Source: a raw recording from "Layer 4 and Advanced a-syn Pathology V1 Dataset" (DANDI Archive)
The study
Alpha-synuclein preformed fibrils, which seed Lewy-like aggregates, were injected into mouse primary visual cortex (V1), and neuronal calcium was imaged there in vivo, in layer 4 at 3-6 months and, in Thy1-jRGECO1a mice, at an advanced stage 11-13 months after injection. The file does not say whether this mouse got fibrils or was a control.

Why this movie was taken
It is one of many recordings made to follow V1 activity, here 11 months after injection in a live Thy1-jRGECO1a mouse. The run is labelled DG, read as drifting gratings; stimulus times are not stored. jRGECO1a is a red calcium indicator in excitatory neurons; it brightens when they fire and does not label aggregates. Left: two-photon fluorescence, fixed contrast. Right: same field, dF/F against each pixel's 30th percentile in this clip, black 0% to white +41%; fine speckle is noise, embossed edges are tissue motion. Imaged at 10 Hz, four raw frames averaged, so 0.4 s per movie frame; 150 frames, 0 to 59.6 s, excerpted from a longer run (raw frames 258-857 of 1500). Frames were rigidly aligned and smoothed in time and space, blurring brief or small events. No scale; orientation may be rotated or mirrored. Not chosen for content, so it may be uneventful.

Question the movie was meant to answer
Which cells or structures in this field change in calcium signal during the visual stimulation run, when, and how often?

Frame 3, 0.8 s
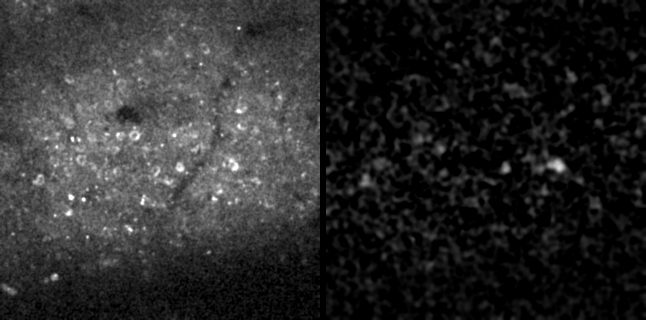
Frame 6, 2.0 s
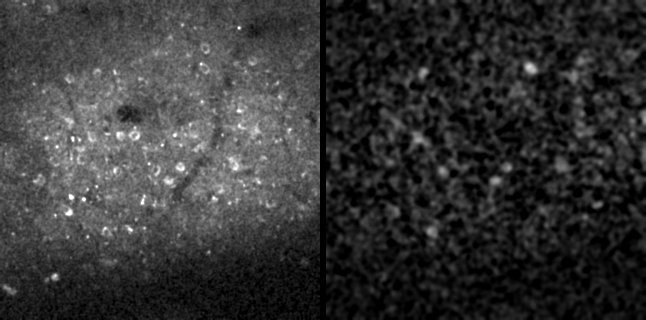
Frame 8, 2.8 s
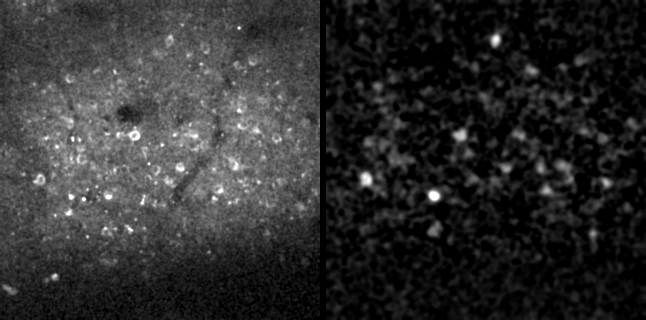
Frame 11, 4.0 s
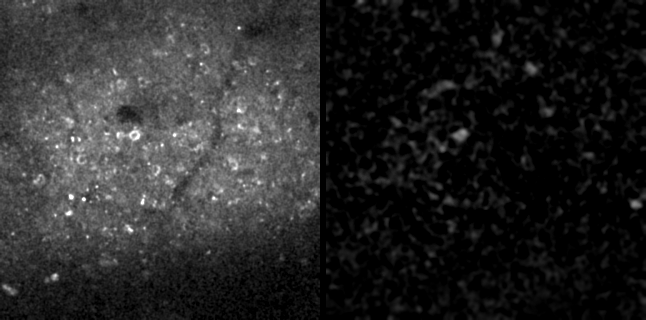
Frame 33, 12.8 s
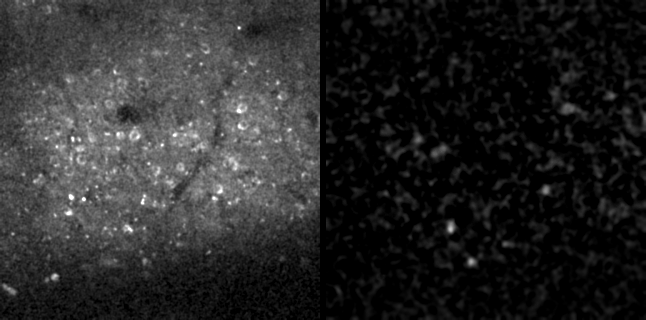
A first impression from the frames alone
One V1 neuron moves from one response per 4 s cycle to two, about 2 s apart, with its strongest responses partly shifting to the opposite half-cycle. Seen: from about 7 to 27 s the kymograph shows mostly one bright response per cycle, near the population peak (about 7, 10.8, 14.4, 18.4 and 26.6 s). Later it shows pairs at about 26.6/28.8, 41/43 and 46.8/48.6 s, and a strong early response at 53 s with a weak one near 54.4 s. The added responses fall about 1.5 to 2.5 s from the main phase; a weak pair is also present at about 1 and 2.8 s. Inference: the cell may answer two events per cycle, such as grating onset and offset, with the second gated by brain state, adaptation or changing inhibition. At 28.8 s part of the signal comes from its touching neighbour, so contamination must be excluded.

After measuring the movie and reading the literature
One visual neuron loses its steady rhythm
During a presumed repeating visual stimulus, one brain cell that first brightened at nearly the same point of each four-second cycle later brightened at scattered points, but one minute of data cannot tell a real change in its response from self-generated activity or a changing stimulus.

What would decide the cause cannot be run here: there are no stimulus times, no pupil or running record, and no second visual run of this field. The claim kept is about one cell in one movie.

The cell beside the oblique vessel is an active V1 neuron in a driven field. The population rhythm is 3.96 s; a similar rhythm is in three of three other grating runs opened and absent from the spontaneous run of this field. Thirty-nine of 90 cells lock to the cycle, against 3 at a control period and 2 of 104 in the spontaneous run. They form two groups about 2 s apart, 26 near 3.1 s and 12 near 1.3 s. Onset and offset is a natural guess, but untested.

For seven cycles the cell brightens mostly with the larger group. In the next eight its phase scatters and the 4 s component falls from 14.8 to 1.3 points. The strong off-phase events at 41.2 and 53.2 s are its own; the neighbour dominates at 21.6 s, mostly at 48.8 s, and shares 28.8 s.

The stated pattern, one response becoming two, is not supported. The 2 s component does not clearly rise (p=0.17), a pair occurs in the first cycle, activity is weak at about 31-39 s, and the last cycle has one response at the old phase. Late in the clip the trace follows neither group. "Loses regular timing" fits better than "doubles".

In the spontaneous run the same cell made nine events in a minute, so off-phase firing is expected. But matched counting goes partly against this as the full answer: six off-phase events against 3.4 expected (P=0.13), and five late against 1.8 (P=0.036); with larger events only, three late against 1.0 (P=0.08). Allowing for uncertainty in the spontaneous rate gives P=0.07-0.14. My more lenient figures in a check mixed two counting rules and are not used.

The early/late change has nominal p of 0.004-0.03, rising to 0.03-0.13 when the split may move, in a cell chosen by eye from 90. Fifteen of 90 cells show a nominal early/late change here, against 4 of 104 in the spontaneous run, though other grating runs give 4 of 100 and 11 of 118. So stimulus order or state stays open.

Averaging may merge close peaks but cannot produce late-only scatter; a 60 s excerpt may simply catch an irregular stretch. Injection status is unknown, so pathology cannot be inferred. Biphasic V1 responses (PMC4537103) and state-linked variability (PMC9481246) are known. The full 1500 raw frames with stimulus order would settle it.

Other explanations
1. Stimulus order, adaptation or brain state changing which part of the cycle drives the cell, with no fixed second response (about 25%). For: 15 of 90 cells show a nominal early/late change in their 4 s vector here, against 4 of 104 in the spontaneous run; cell 170,39 changes phase with smaller p than A. Against: only 4 of 100 and 11 of 118 cells do so in two other DG runs, only 3 of 90 here change 4 s amplitude (chance about 4.5), and mean 4 s amplitude is unchanged (3.59 to 3.66). No stimulus, pupil or running record: untestable.
2. Two stimulus events per cycle, such as onset and offset, the second gated on late (about 25%). For: locked cells form two phase groups about 2 s apart (12 near 1.3 s, 26 near 3.1 s), three to five late events fall in the opposite window, and the excess over the spontaneous rate leans this way. Against: late correlation with the opposite group 0.02; no clear 2 s component; 4 of 90 cells have at least four events in both windows.
3. Neighbour contamination for the whole effect (about 3%): explains 21.6 s, most of 48.8 s and part of 28.8 s, not 41.2 or 53.2 s.
4. Motion, bleaching or display (about 2%): shifts at most 1 px, soma-shaped isolated events, surround subtracted.
A fibril effect is untestable: injection status unknown.

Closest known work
Nearest opened: PMC4537103 (passages read): awake mouse V1 neurons fire early or late, and the membrane potential responds twice, after brief grating flashes. Same: two response times in V1 after one grating. Differs: 0.05 s flashes, electrophysiology, late field response not evident with flashes over 200 ms, no change over a run. What is left as new is only an untested loss of cycle locking in one cell.
PMC9481246 (passages read): V1 responses to repeated movies become less similar as pupil size changes. Same: variation of repeated responses. Differs: natural movies, population level, no pupil data here.
PMC8643497 (passages read): after striatal fibril injection, cortical neurons are more active at rest and during whisking. Same: alpha-synuclein seeding, in vivo calcium imaging. Differs: whisking, no cycle timing.
Not opened, abstract only: PMC3662720 (adaptation shifts orientation preference in mouse V1), PMC3789212 (contrast adaptation), PMC9981605 (expectation effects), PMC8397766 (drift across days; gratings stable).

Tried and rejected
Frequency doubling: 2 s component not clearly increased. Neighbour as sole source: rejected by far-half trace and unmixing. Late switch to the opposite-phase group: correlation 0.02. General loss of 4 s locking: mean amplitude 3.59 early, 3.66 late over 119 cells; A ranks first in both the 4 s drop and the 2 s gain, partly because it is among the brightest. Period varied 3.92-4.00 s: fixed-split p 0.004-0.03, best-split 0.03-0.13, phase-only 0.04-0.12. Cell 219,191 shows no change; 170,39 does. Control period 3.3 s: 3 of 90 locked against 39 at 3.96 s. Ongoing activity as a proven, sufficient cause: withdrawn after matched counting.
Processing: averaging four frames and 1-2-1 smoothing broaden events and can merge or hide close pairs (also early ones), but cannot move a peak by 2 s or scatter it only late. The excerpt could create the appearance: 15 cycles from a 1500-frame run may catch a passing stretch of irregular timing.

